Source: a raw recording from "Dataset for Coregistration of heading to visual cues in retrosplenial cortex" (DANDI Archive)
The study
The authors ask how mouse retrosplenial cortex aligns the sense of heading with visual landmarks. Awake, head-fixed mice stand in an air-floated circular chamber with cues on its wall. A motor turns the chamber and the mouse walks with the floor, so its heading relative to the cues changes while its head stays still.

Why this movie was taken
It is one of many recordings of local neurons or incoming axons. Here, axons and boutons from higher visual areas AM/PM are imaged by two-photon microscopy in retrosplenial cortex of female mouse SKKS103 (Slc17a7-Cre, viral GCaMP7b, brighter when an axon is active; some file fields say GCaMP6s and soma). Identical cues are on opposite walls; lighting is not recorded. One grayscale panel, 1.09 µm pixels, about 414 µm across. The clip is an excerpt, 0 to 53.7 s, 180 frames about 0.3 s apart, each averaging 3 raw frames, binned 2x2 and lightly smoothed, so brief events are blunted. Contrast is fixed; motion and bleaching are uncorrected. The chamber is still until 3.8 s (heading 55°), then turns at about 20°/s from 3.9 s to the end, returning to the starting heading at 22.3 and 40.6 s.

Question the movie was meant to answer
Does activity of these axons vary with chamber motion or heading, and if so, when and where in the field?

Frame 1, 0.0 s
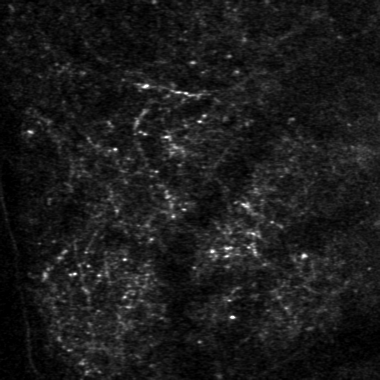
These are axons of excitatory neurons in higher visual areas AM/PM, running through retrosplenial cortex and carrying visual signals to local cells that combine them with heading. Each spike opens calcium channels in the axon and its boutons. Calcium drives transmitter release and also binds GCaMP7b, so a bouton brightens within a fraction of a second and fades more slowly as calcium is cleared. Nearby boutons that flash together may belong to one axon.

Here the axons form a patchy plexus: a bright, beaded segment crosses the upper field, short varicose stretches and isolated puncta, probably boutons, are scattered below, and a dense cluster lies right of a dark central gap, which is probably a blood vessel or its shadow. The haze between them is likely finer or out-of-focus axons.

The chamber is still at 55°, so this is the stationary reference. Some boutons already stand out, but one frame cannot separate ongoing firing from high GCaMP content. Rotation will move the cues across the retina and make the mouse walk. A response to motion should start with the turn and persist, whereas heading tuning should recur at the same angle each lap, perhaps twice per lap because the opposite cues are identical.

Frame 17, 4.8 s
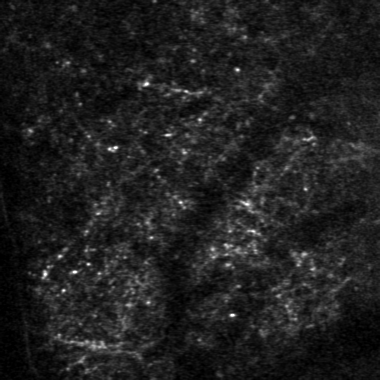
Individual AM/PM axons switch on and off while the chamber is still, so part of this input varies without any change in heading. A branched, varicose axon at the bottom left emerges by 2.4 s, a short curved segment right of the gap jumps on at 2.7 s, and a transverse band of axons beside the branched one flares at 3.3 s and is already fading by 4.2 s. The beaded fibre below the upper bright segment fades over the first 2 to 3 s. The tissue moves less than 1 µm and the left-edge fibre stays sharp meanwhile, so these are probably calcium transients. Eye movements, arousal or the mouse stepping could drive such firing, but none is visible here.

The whole plexus then brightens as the chamber starts to turn. Mean fluorescence is about 12% above its resting level at 4.5 s and 24% at 4.8 s, about 18° into the turn, and the rise covers most of the field. Many axons may be responding to moving cues or walking. However, the left-edge fibre dims in the same frames and the tissue shifts about 2.5 µm, so a depth change probably contributes and the size of any motion response is uncertain.

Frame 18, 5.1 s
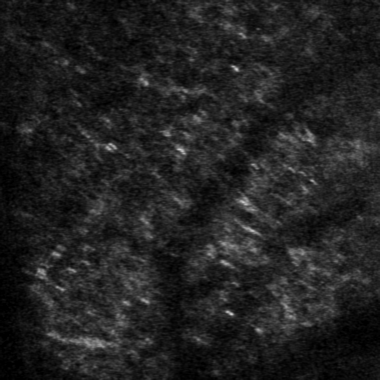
The brain itself moves here, probably because the mouse steps or braces as the floor carries it round, about 24° into the turn. In other awake mice, the brain can also shift several micrometres in depth, enough to change how bright a bouton looks [PMC7318612]. Boutons across the whole field become parallel oblique streaks or doublets, including the pair left of centre and the cluster beside the gap, and most sit about 3 µm from their positions at 4.8 s. Separate axons would not change shape together through calcium, so this is tissue displacement blurred within the averaged frame.

The dimming of the upper beaded segment and the lower-left varicose fibre therefore cannot be read as silencing, since smear spreads their light and a depth shift may add to it. Smear alone does not raise total light, yet mean fluorescence now peaks about 33% above rest and nearly nine-tenths of the field is brighter. That rise began before the jolt, so many axons were probably recruited by the turn or by walking, with depth change adding an unknown share.

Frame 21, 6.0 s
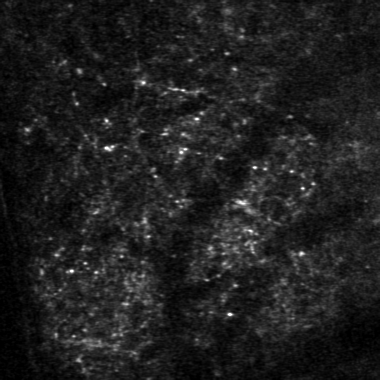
The brain begins to settle after the jolt while the chamber keeps turning, reaching about 42° into the turn. By 5.4 s the oblique streaks have tightened into round boutons, but the tissue is then at its farthest, more than 5 µm from rest, and is still about 4 µm away at 6.0 s. The mouse may therefore be holding a new posture, rather than making a single step. The upper beaded axon sharpens again and the fibre at the left edge partly returns by 6.0 s, which supports a depth shift and means their recovery need not be renewed firing.

Individual boutons now diverge. Right of the gap, one punctum dims after 5.7 s while another about 10 µm from its neighbour brightens, and a bouton farther below strengthens steadily. The lower-left varicose fibre fades as other axons sharpen. Such opposite changes suggest calcium rising in some axons and clearing in others, though small depth differences could contribute. The bouton pair above centre stays bright after the blur, so smear did not create it. Mean fluorescence has eased only to about 23% above rest, so the broad brightening outlasts the blur.

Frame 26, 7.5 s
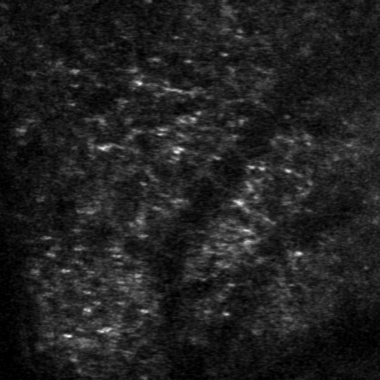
The mouse probably steps or braces again: the brain lurches about 65° into the turn, after drifting back about 2.5 µm toward its resting position from 6.0 to 6.9 s. Boutons across the field smear obliquely at 7.2 s, then almost horizontally at 7.5 s, lying about 6 µm from where they were at 6.9 s. The changing smear direction implies continuing tissue motion. Repeated jolts make the earlier one look less like a single startle at turn onset and more like intermittent walking or bracing.

The calmer period offers better evidence of firing. One bouton at the lower left brightens by 6.3 s while its neighbours stay sharp, then remains bright, suggesting local calcium entry. A thin process joining the pair left of centre to boutons farther up also becomes clearer by 6.9 s; these may share an axon, though slight refocusing could reveal it. New lower-left streaks at 7.2 s and the dimming of sharp boutons right of the gap coincide with the jolt, so neither establishes a calcium change. The field is still about 17% brighter than at rest at 6.9 s, but less so right of the gap, so the broad response to the turn is subsiding unevenly.

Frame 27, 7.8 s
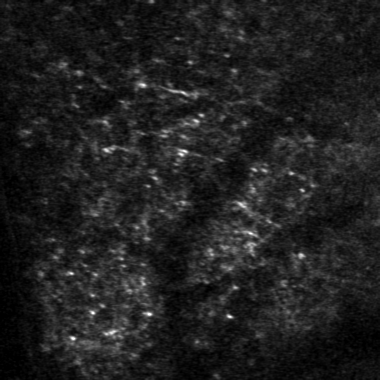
The brain springs back from the second lurch within about 0.3 s, while the chamber carries the mouse a little past 70° into the turn. AM/PM boutons across the field tighten from horizontal streaks into round puncta and shift together by about 4 to 5 µm, undoing most of the earlier displacement. This quick recovery fits a single step or brace that ends while rotation continues.

Some of the apparent brightening is therefore refocusing: the upper beaded axon sharpens, and a thin process emerges from the bright boutons above centre toward a punctum beside the gap, suggesting that they share an axon. In the lower left, several boutons that were faint at 6.9 s now stand out strongly, alongside the one already bright. Calcium may be rising in them, but because they appear during the jolt a new depth is as likely. Mean fluorescence remains about a quarter above rest, so the broad brightening that began with the turn persists beneath these local changes.

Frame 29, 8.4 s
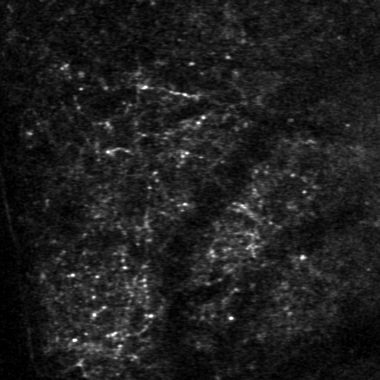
The brain continues to settle after the second lurch, now nearly 90° into rotation. AM/PM boutons become compact by 8.1 s, then the left-edge fibre and the branched axon at the bottom left re-emerge by 8.4 s. The edge fibre's return is refocusing. The branched axon is less certain, because at rest it brightened while that fibre stayed sharp, so it may be firing again. The pattern seen before the turn does not come back as a whole, so the brain has either settled at another depth or a different set of axons is now active.

Some differences are less uniform. The bouton pair above centre and two puncta beside the gap dim despite the sharper focus, while a bouton below centre brightens. Calcium may be clearing from some axons and rising in another, although a depth shift could do the same. A curved process reaching a lower-left bouton, faint at 6.6 to 6.9 s, is clearer at 8.1 s and persists, so these probably share an axon.

The link from the bouton pair toward the gap, which I read as one axon, now breaks into a short stretch and a separate punctum; smear had probably exaggerated it.

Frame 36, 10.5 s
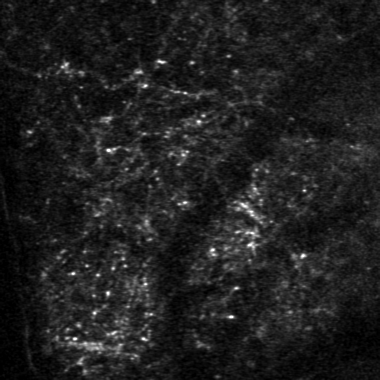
Some AM/PM axons appear to become active during steady rotation, between about 90° and 130° into the turn, with no new jolt. The transverse band of axons at lower left brightens, clearly by 9.6 s, with the branched axon beside it, as both did during a burst at rest. At the gap-side edge of the dense cluster, two adjoining boutons stand out by 9.0 s: the upper regains the brightness it had before the turn, so it may only have refocused, while the lower becomes about twice as bright as it was at rest, suggesting calcium entry or a new depth.

A different group joins late: by 10.2 s a sinuous, varicose process emerges across the upper left, with a bright bouton above the upper beaded axon, and by 10.5 s a fine arc shows near the top of the gap. Several fine processes appearing together could instead reflect slow drift in depth, and the curved lower-left process fades meanwhile.

Staggered onsets, on top of the broader rise that began with the turn, fit heading or cue-position signals, but arousal or eye movements remain possible. Heading tuning predicts recurrence near 27 to 29 s, perhaps also near 18 to 20 s because the cues are identical.

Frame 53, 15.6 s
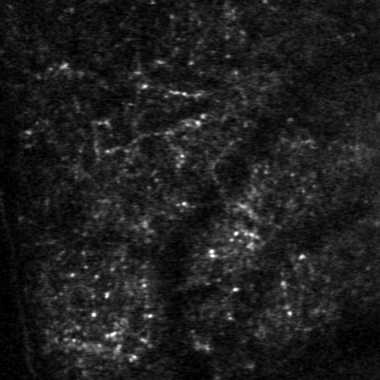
One AM/PM axon appears to switch on late in this stretch, roughly 215° to 230° into the turn. By 15.6 s a beaded process of about 115 µm stands out from the pair left of centre to the boutons above the gap, including parts barely visible at 14.7 s. Nearby boutons stay in place and many elsewhere dim, favouring calcium entry along one axon over general sharpening, though a depth shift could help reveal it. This axon also seemed clearer at 6.9 s, almost half a lap earlier, as the identical cues could produce; recurrence near 25 s would test that.

Other axons follow different time courses. The two boutons at the gap edge stay bright through 14.7 s, so the weakening I noted at 10.5 s was not the end of their response, and any tuning is broad. The upper-left sinuous process and the arc fade early, while the lower-left band dims late. A bouton below the dense cluster dims, recovers, then dims again, implying intermittent firing.

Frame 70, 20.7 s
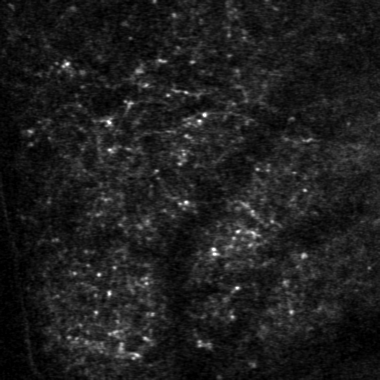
The long AM/PM axon that emerged at 15.6 s stays active for several seconds, then quietens: its beads remain visible through 18.9 s (about 295° into the turn), weaken by 19.8 s and are patchy by 20.7 s. A gradual loss while the boutons at its upper end stay bright fits calcium clearing as spiking subsides. The tissue shifts only 1 to 2 µm from 19.8 to 20.7 s, so refocusing may contribute.

Other inputs change at other times. The lower-left band flares briefly at 18.0 s, about 275° into the turn. Its rise near 9.6 s came almost half a lap before, as identical cues predict, but this flare is weaker and not yet a pattern. The bouton above the upper beaded axon, which had dimmed, jumps up again at 19.2 s, and the pair just above the left pair strengthens from about 16 s and is bright, with a branched process, by 20.7 s. An oblique process at the cluster's upper edge brightens briefly near 17.7 s.

The two gap-edge boutons barely change, which weakens my heading-tuned reading of them. The fine arc repeatedly fades as the gap's outline blurs, so its earlier appearance was probably a depth effect.

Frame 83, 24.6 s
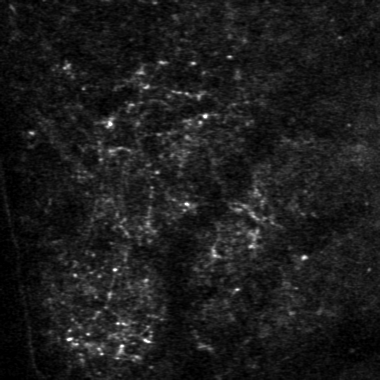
The lower-left AM/PM band fires just as the chamber completes its first lap. Its fluorescence roughly doubles within one 0.3 s step at 22.2 s, peaks at 22.5 s, and falls by about half over the next 2 to 3 s, before separate boutons dominate at 24.6 s, about 45° into lap two. The rest of the field does not jump with it, so this abrupt rise and slow decay is a calcium transient, not a change of focus. It follows the flare at 18.0 s by only about 85° of turn, which weakens my half-lap reading; bouts tied to arousal, walking or eye movements fit as well. The band also fired at rest at this same heading.

The brain also seems to rock in depth. At 24.6 s the left-edge fibre sharpens and the upper of the two gap-edge boutons fades, whereas at 24.0 s the fibre is dimmer and that bouton is bright. The beaded vertical axon and oblique process left of the gap, clearest at 24.6 s, therefore probably came into focus, although added firing is possible. The long axon above the gap is patchy but strengthening, near its predicted return at 25 s.

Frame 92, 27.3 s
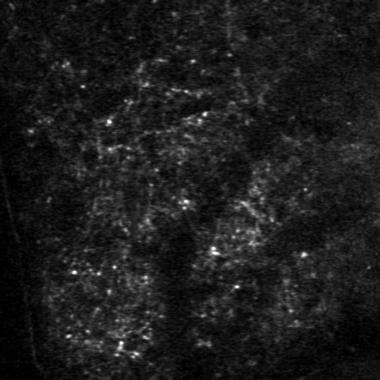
The long AM/PM axon above the gap returns on schedule as the chamber passes from about 45° to 100° into lap two. It brightens at 24.9 s and runs almost continuously through 25.5 s, about 55° to 60° into the lap, as strongly as at 6.9 s, when the heading was nearly the same, and a little over half a lap after its emergence near 15.3 s. It fades by 27.0 s and reappears more faintly at 27.3 s. The upper beaded axon and left-edge fibre are also sharp near 25 s, so focus probably adds to the match.

The lower-left plexus quietens: its band and separate boutons weaken and are subdued by 27.0 to 27.3 s apart from a small group at its lower edge. This fits calcium clearing, and because the band was brightening at similar headings in lap one, simple heading tuning looks less likely.

Both gap-edge boutons are bright again at 27.3 s, but they have been bright for most of the turn and the upper one tracks focus. The beaded vertical axon and oblique process fade together as tissue shifts about 3 µm, supporting a depth change. One lower-left bouton strengthens against this dimming, possibly through renewed firing.

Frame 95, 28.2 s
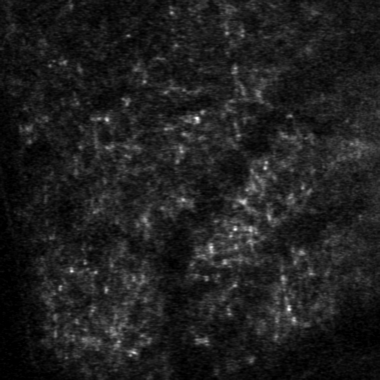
The brain lurches again at 28.2 s, about 115° into lap two, probably because the mouse steps or braces. Boutons across the field smear lengthwise and shift together by about 2 to 3 µm, so the sudden loss of the long axon above the gap cannot be read as silence.

Before the lurch, that AM/PM axon still ran almost continuously from the left pair to the boutons above the gap at 27.6 to 27.9 s, less brightly than at 25 s. Together with its run at 24.9 to 25.5 s, it has now been visible in the part of lap two that lies about half a lap from its active stretch at 15.6 to 18.9 s, although one recurrence does not establish cue tuning.

Depth was already drifting: the left-edge fibre fades while the arc and several cluster puncta sharpen. A beaded axon below and right of the cluster emerges progressively from 27.6 s and is bright at 28.2 s despite the blur; it may be firing, but drift could also reveal it.

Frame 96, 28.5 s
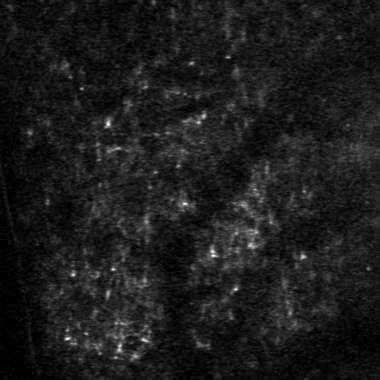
The brain rebounds within about 0.3 s of the lurch, roughly 120° into lap two, but settles at a different depth. AM/PM boutons tighten from streaks into compact spots and shift together by about 4 µm, as when an earlier step or brace ended. The left-edge fibre sharpens again and a network of short processes and boutons at the lower left comes back with it. The same network stood out at 24.6 s, when that fibre was also sharp, so refocusing explains its return better than new firing. The separate branched axon at the bottom left and the band stay quiet.

The beaded axon below and right of the cluster, which I thought might be firing at 28.2 s, is now faint. Such a loss is probably too fast and too well timed with the depth change to be calcium clearance alone, so drift most likely revealed it.

Part of the long axon above the gap reappears, confirming that blur had hidden it. Both gap-edge boutons are bright beside the sharp left-edge fibre; the upper one faded in that situation before, so it may hold more calcium now, though the depths may not match exactly.

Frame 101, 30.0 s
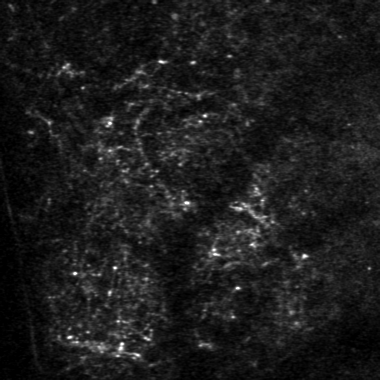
Several AM/PM inputs return together about 135° to 152° into lap two, a hint of activity locked to rotation. By 29.4 s a bright bouton and an oblique process stand out above the upper beaded axon. A similar pair emerged near 10.2 s, so it returns within roughly 20° to 30° of turn, but it also brightened at about 19 s and 24 s, so this heading is not special to it. The lower-left band jumps at 30.0 s while most of its surroundings stay level, another calcium transient, slightly later in the lap than its rise near 9.6 s.

Depth drift is a serious rival for the rest. A varicose process far to the left, a curved, beaded process right of the left pair and the branched process at the cluster's upper edge strengthen over the same second. The far-left process is not the sinuous one that emerged at 10.2 s, which returns only faintly. It and the curved process were visible at 0.0 s, when the mouse faced another heading. The left-edge fibre stays visible, so this is not simply the earlier focus shift repeating. If the mouse's posture shifts its brain similarly each lap, depth changes alone could recur with heading; they need not reflect tuning.

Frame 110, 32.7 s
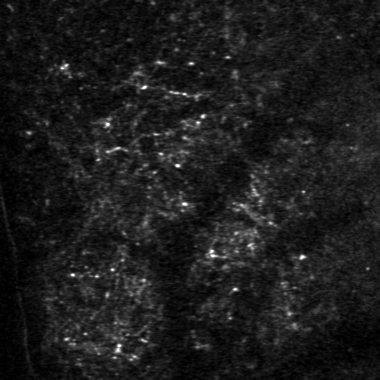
Different AM/PM axons take over as the chamber passes from about 150° to 205° into lap two. The varicose process far to the left, the oblique process above the upper beaded axon and the curved process right of the left pair fade between 30.3 and 31.8 s. The lower-left band fades with them, roughly halving within about 1.5 s of its jump, as expected if calcium is being cleared.

A single bouton left of the gap jumps to nearly its full brightness between 31.2 and 31.5 s and stays there, while its neighbours barely change and the field hardly moves. This suggests calcium entry, though a small change of depth at that bouton cannot be excluded.

By 32.4 s the long axon above the gap returns, as a bright curved stretch and a middle stretch leading to the upper boutons. Its return is about 25° earlier than its clear emergence in lap one and a little under half a lap after its run near 25 s. The upper beaded axon and left-edge fibre sharpen with it as tissue shifts about 2 µm, so depth may explain part of both changes.

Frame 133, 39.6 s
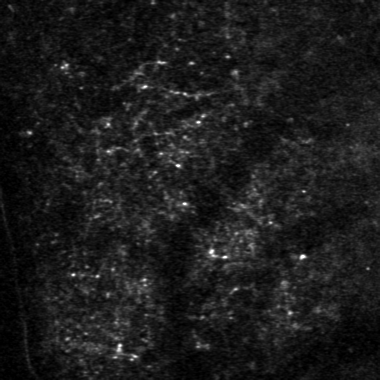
The AM/PM input gives a close lap-to-lap repeat roughly 270° to 290° into lap two. The lower-left band jumps at 36.0 s, about 270° into the lap, within about 5° of its brief flare at 18.0 s, then decays over 2 to 3 s. The long axon above the gap runs nearly continuously at 36.0 and 37.2 s, then becomes patchy by 38.4 s. In lap one it was active, then faded, at similar headings, so my cautious reading of its return at 32.4 s was too weak. It was also continuous roughly half a lap earlier, at 24.9 to 25.5 and 27.6 to 27.9 s, as identical cues predict.

The bouton left of the gap stays near its maximum throughout, 8 s after it switched on. One burst would have decayed by now, so the axon is firing persistently or the bouton has simply settled into focus.

Not everything is locked: the oblique process above the upper beaded axon and its end bouton return from about 33 s and stay prominent to about 38 s, only seconds after their last appearance, which weakens my heading-linked reading of them. Depth changes or behaviour repeated each lap remain possible.

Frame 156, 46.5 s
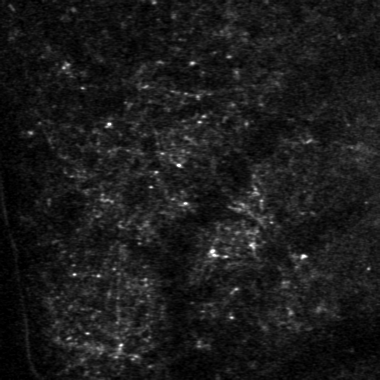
Two AM/PM inputs behave differently as lap three begins. The lower-left band jumps at 40.2 s, as the chamber comes back to its starting heading, peaks at 40.5 s and fades by 43.2 to 44.1 s. It fired within about 10° of this heading at the end of the previous lap, which strengthens the case for heading-related activity I had discounted, although it also fires elsewhere in the lap. The long axon above the gap, by contrast, stays patchy and is largely lost by 46.5 s, although a repeat of lap two predicted it between 43 and 46 s. My half-lap reading is therefore weaker, though a short bout could be missed.

One of two puncta left of the gap emerges by 44.1 s and both persist while neighbouring boutons barely change, suggesting sustained calcium entry. From 45.3 s, about 90° into the lap, beaded processes at the cluster's upper and right edges brighten, somewhat earlier than in lap two. The left-edge fibre sharpens and the upper beaded axon dims meanwhile, so a depth shift probably contributes.

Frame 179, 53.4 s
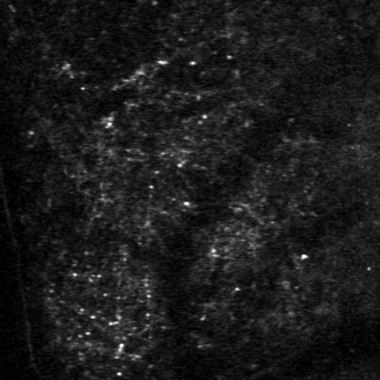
A group of AM/PM axons becomes prominent about 205° into lap three. By 51.0 s the oblique process above the upper beaded axon brightens with its end bouton, and both are bright at 53.4 s (about 250°). The process was also visible at similar headings at 33.9 to 36.0 s, so I may have discounted its heading link too readily. Yet its earlier appearance, near 125° to 150° in laps one and two, is not evident this lap. The pair just above the left pair is bright too, but it has been for most of the time since about 21 s; the left pair itself, where the long axon starts, has become faint.

A vertical beaded process emerges below one of the two puncta left of the gap, probably the same axon. Both puncta had weakened at 48.9 to 49.8 s amid changing focus, so my "sustained calcium entry" is less secure.

By 53.4 s lower-left boutons stand out individually and the gap-edge boutons dim, while the left-edge fibre, briefly weaker near 51.5 s, is sharp again. This suggests mixed calcium and depth changes. The long axon shows no clear continuous run. Input remains variable; heading tuning is suggested, not established.

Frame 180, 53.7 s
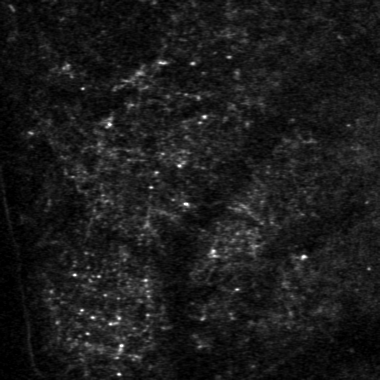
The AM/PM input changes little in the last 0.3 s, about 257° into lap three, as the chamber keeps turning. The bright boutons, including the pair above the left pair and the two puncta left of the gap, hold their positions and most of their brightness, so there is no new jolt.

The oblique process at the cluster's upper edge becomes clearer. It was also visible near 265° to 270° in laps one and two, so calcium may be rising in a heading-related axon, but it was brightest about 100° to 160° into lap one, which argues against this. Fine processes below the cluster and the vertical process left of the gap, which now seems to fork, sharpen at the same moment, while some lower-left boutons dim. A slight depth shift explains this mixture at least as well.

The long axon remains discontinuous where it was active in lap one, weakening its heading link. On top of the broad brightening that began with the turn and has since faded, these axons vary individually; some repeats suggest heading tuning, but tissue motion and only three incomplete laps leave it unproven.

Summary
Excitatory AM/PM axons carry visual signals into retrosplenial cortex. Spikes let calcium into their boutons, triggering transmitter release and brightening GCaMP7b. Some axons already varied while the chamber was still (0 to 3.8 s), including the lower-left band, which fired at 3.3 s. As rotation began, fluorescence rose across nearly nine-tenths of the field, from 4.5 s to a peak about 33% above rest at 5.1 s. It was still about 15% up at 9 to 18 s and close to rest by the end. On top of this, small groups changed at different times. The band fired in abrupt, slowly decaying transients at 22.2, 30.0, 36.0 and 40.2 s, with a slower rise near 9.6 s and a weak flare at 18.0 s. The long axon above the gap was clearest at 6.9, 15.0 to 18.9, 24.9 to 25.5, 27.6 to 27.9 and 32.4 to 37.2 s, without a clear continuous run in lap three.

The brain lurched at 5.1, 7.2 to 7.5 and 28.2 s, probably with steps or bracing, and the pre-turn pattern never fully returned. Many appearances and losses are therefore mixtures of calcium and focus. The band's transients, abrupt while its surroundings stay level, are the best evidence of firing.

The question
The movie answers it partly. A broad brightening starts within about a second of the turn, before the first lurch, and fades over tens of seconds, so these axons probably respond to chamber motion, moving cues or the walking that goes with it. Depth change contributes: the lurch at 28.2 s alone raised the signal by several percent. But when the left-edge fibre was again nearly as sharp, at 10 to 18 s, the field was still about 15% brighter. In this dataset, a second AM/PM recording from this mouse brightened by about 10% at two turn onsets, and two from mouse SKKS098 by about 60%; one from mouse SKKS097 did not.

Heading dependence is suggested by the band, which fired within about 10° of the starting heading at the ends of laps one and two and near 270° in both, and by the long axon, which recurred about every half lap in laps one and two, as identical cues predict. Against it, the band also fired at other headings and at rest, and the long axon fails to recur clearly in lap three. Other candidates are weaker: the oblique process and its end bouton brighten at many headings, and the far-left process seen at 30.0 s is not the one seen at 10.2 s. Lap-locked posture or depth changes remain possible; two full laps and a partial third cannot decide.

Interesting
First, the upper beaded axon is bright at 0.0 s and again at 34 to 36 s during rotation, but declines to a few weak beads by 53.7 s, although the left-edge fibre stays sharp. Rotation as such does not silence it. Falling activity, or uneven tilt, could explain the late decline. Confidence is low. Repeated stop-and-turn blocks with depth tracking would test it.

Second, the lower-left band brightens as a group with the branched axon beside it, most strongly at rest, whereas separate boutons dominate at 7.8 and 53.7 s. One branching axon or several co-active inputs could supply it. Confidence is high for grouped calcium transients, low for their source and trigger. Sparse labelling, eye tracking and bouton correlations after registration could separate these.

Third, a bouton left of the gap reaches nearly full brightness within one frame at 31.5 s and stays bright to the end, 22 s later. Persistent firing would explain it, but so would a bouton that moved into focus and stayed there. Confidence is low. Fast volumetric imaging with a calcium-insensitive marker would test this.

